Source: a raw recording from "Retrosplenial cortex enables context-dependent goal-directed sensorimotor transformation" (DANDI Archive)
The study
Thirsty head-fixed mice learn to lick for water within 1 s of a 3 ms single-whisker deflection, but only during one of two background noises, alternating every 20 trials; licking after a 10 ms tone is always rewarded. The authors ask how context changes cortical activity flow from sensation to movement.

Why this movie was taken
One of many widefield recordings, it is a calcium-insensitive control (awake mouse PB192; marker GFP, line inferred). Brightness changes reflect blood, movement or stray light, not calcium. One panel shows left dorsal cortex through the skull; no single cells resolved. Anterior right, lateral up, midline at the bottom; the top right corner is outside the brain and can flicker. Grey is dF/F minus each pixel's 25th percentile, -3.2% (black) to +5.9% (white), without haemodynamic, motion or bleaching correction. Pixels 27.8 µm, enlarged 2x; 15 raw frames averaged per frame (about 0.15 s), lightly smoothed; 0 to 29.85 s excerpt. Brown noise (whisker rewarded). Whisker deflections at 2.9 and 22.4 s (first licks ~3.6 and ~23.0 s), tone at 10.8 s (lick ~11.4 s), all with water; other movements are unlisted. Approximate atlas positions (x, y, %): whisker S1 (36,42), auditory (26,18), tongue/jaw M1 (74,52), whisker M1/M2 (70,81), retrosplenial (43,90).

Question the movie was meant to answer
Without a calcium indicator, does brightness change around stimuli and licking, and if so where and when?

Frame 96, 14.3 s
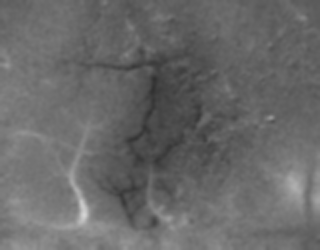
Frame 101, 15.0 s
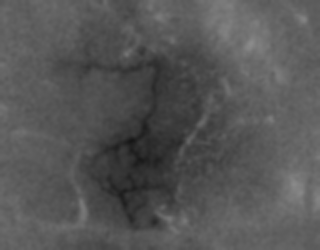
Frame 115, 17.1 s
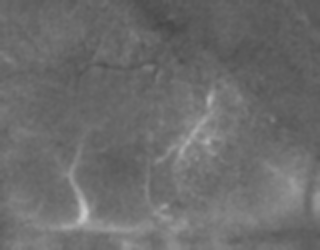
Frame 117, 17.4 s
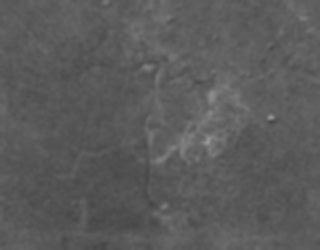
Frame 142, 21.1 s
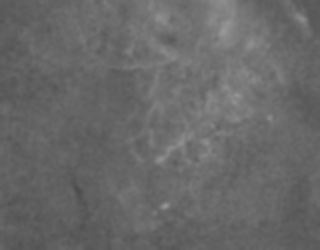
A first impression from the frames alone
A small vessel segment turns bright during the tone trial and stays bright for about 16 s. Seen: in the first trial (4.3-6.0 s) the second vein ends as one curved line. From about 13.7 s a short bright segment appears beside its end. The segment stays as an isolated spot through 17.4-22.2 s, when the vein itself is blended in or dark. In the third trial (24.6 s) it is one arm of a bright fork, and it is still there at 29.9 s. The notes do not describe it. Every other vessel signal here reverses within seconds. Inference: a small tributary may have lost red cells lastingly, through slowed flow, a plug, or rerouting after the strong venous emptying at 13.1 s. A lasting small shift of a bright point, or dural or skull material, could look the same.

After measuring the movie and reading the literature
A pale patch beside a vein shifts, then stays
Once, in one of six recordings, a pale patch about a tenth of a millimetre long appeared beside the end of a brain surface vein in a control mouse with no calcium sensor, shifted slightly during licking, and stayed for about 14 seconds; less blood in a small branch is the likeliest but untested cause.

This is one event in one of six clips. In a mouse whose marker does not report calcium, brightness mostly tells how much light blood absorbs. Veins draining to the midline turn pale when the animal licks, then recover. Beside the end of the second vein, one patch did not recover.

The patch is real. It goes from -0.33±0.09% to +1.03±0.13% relative to its surroundings and lasts to the end, about 14 s after its half-rise. None of 593 random places in the clip changed as much (maximum 0.66% against 1.37%). It does not follow the frontal speck that reports movement, and one-pixel shifts do not produce it. Subtracting a constant per pixel could not create it.

It does not switch on in place. It begins joined to the pale vein end at about 13.3 s and shifts outward by 40-50 µm until 15.7 s; a fixed mixture of start and end pictures fits worse. An earlier 100 µm estimate partly reflected the vein end fading. It is also not the only lasting change in the field.

The cause cannot be settled. Pale, red-cell-poor blood parked in a small branch is my best guess, about 38%. Light and dark bands leaving the same vein end score higher than all 56 control paths, so uneven blood content is visible there, though averaging 15 frames makes speeds only apparent. Lasting narrowing of a branch (22%) and local movement of the vein end (22%) remain. Several measurements speak against my guess: no vessel is resolved under the patch, vein 2's centre moves 1-3 pixels while vein 1 hardly moves, dark lobes around the patch outweigh the bright area, and weak bands on the patch's own path ran toward the vein. Stopped flow and a causal role of licking are untested.

It did not repeat. The same vein end in another session of this mouse pales and recovers in three of three episodes. Four other mice gave no comparable case, only edge effects and one late event too short to judge. In the main clip one of three lick bouts started such a patch.

The source paper, in passages read, uses such mice only as controls and mentions no single vessel. The nearest opened paper shows GFP changes of about 1% that follow vessel dilation (PMC12119086); what is left is one lasting, slightly shifting patch. The raw following minutes with flow imaging would decide.

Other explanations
1. Lasting narrowing of a small vein branch, its emptying spreading along it: about 22%. For: elongated, gradual, advancing edge. Against: unchanged when the main vein refills; no vessel resolved.

2. Local shift or tilt of the vein end relative to skull after licking: about 22%. For: vein 2's fitted centre shifts 1-3 px, and late in bouts 2 and 3 it lies toward the spot's side; dark lobes surround the spot; licking moves the brain (PMC12119086). Against: speck unchanged, vein 1 nearly fixed, spot stays through quiet periods, and bout 1 left none. Overlapping dark vessels could also bias those centre fits.

3. Whole-image drift, focus, saturation or fixed skull/dura speck: about 5%. Against: speck and shift tests.

4. A bright particle or cell group rolling and stopping: about 4%. Plausible apparent speed, but about 100 µm is large and blood cells should not be bright in the likely GAD67-GFP line.

5. A mixture or something else: about 9%.

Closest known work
Nearest opened: PMC12119086 (passages). GFP brightness in awake mouse cortex changes by about 1% with movement and correlates with vessel dilation. Same: calcium-insensitive label, size, likely optical cause. Left as new: a single patch that shifts beside a vein end and stays for about 14 s, seen once.
PMC4065105 (abstract only): uneven red-cell distribution in branching microchannels; in vitro.
PMC12340613 (abstract only): flow stalls in mouse cortex; capillaries, two-photon.
PMC11045747 (abstract only): labelled red cells tracked cortex-wide; labelled cells.
PMC13313688 (source, passages opened): control averages only.

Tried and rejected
Whole-image motion (speck, artificial shifts): rejected. Abrupt plug: rejected. Pure cross-fade of two fixed places: fits worse than a moving spot and fails to mimic it in simulation. The larger travel estimate (100 µm, 40 µm/s) is withdrawn in favour of 40-50 µm. Local vein movement: tested, not rejected. Repeat in the same mouse: not found. Static vessel at the spot: not resolved. Band speed: bands beat 56 control paths, but the speed itself is only apparent. Some size fits failed or merged with the vein; only isolated-spot epochs are used. Nine literature searches found no match.

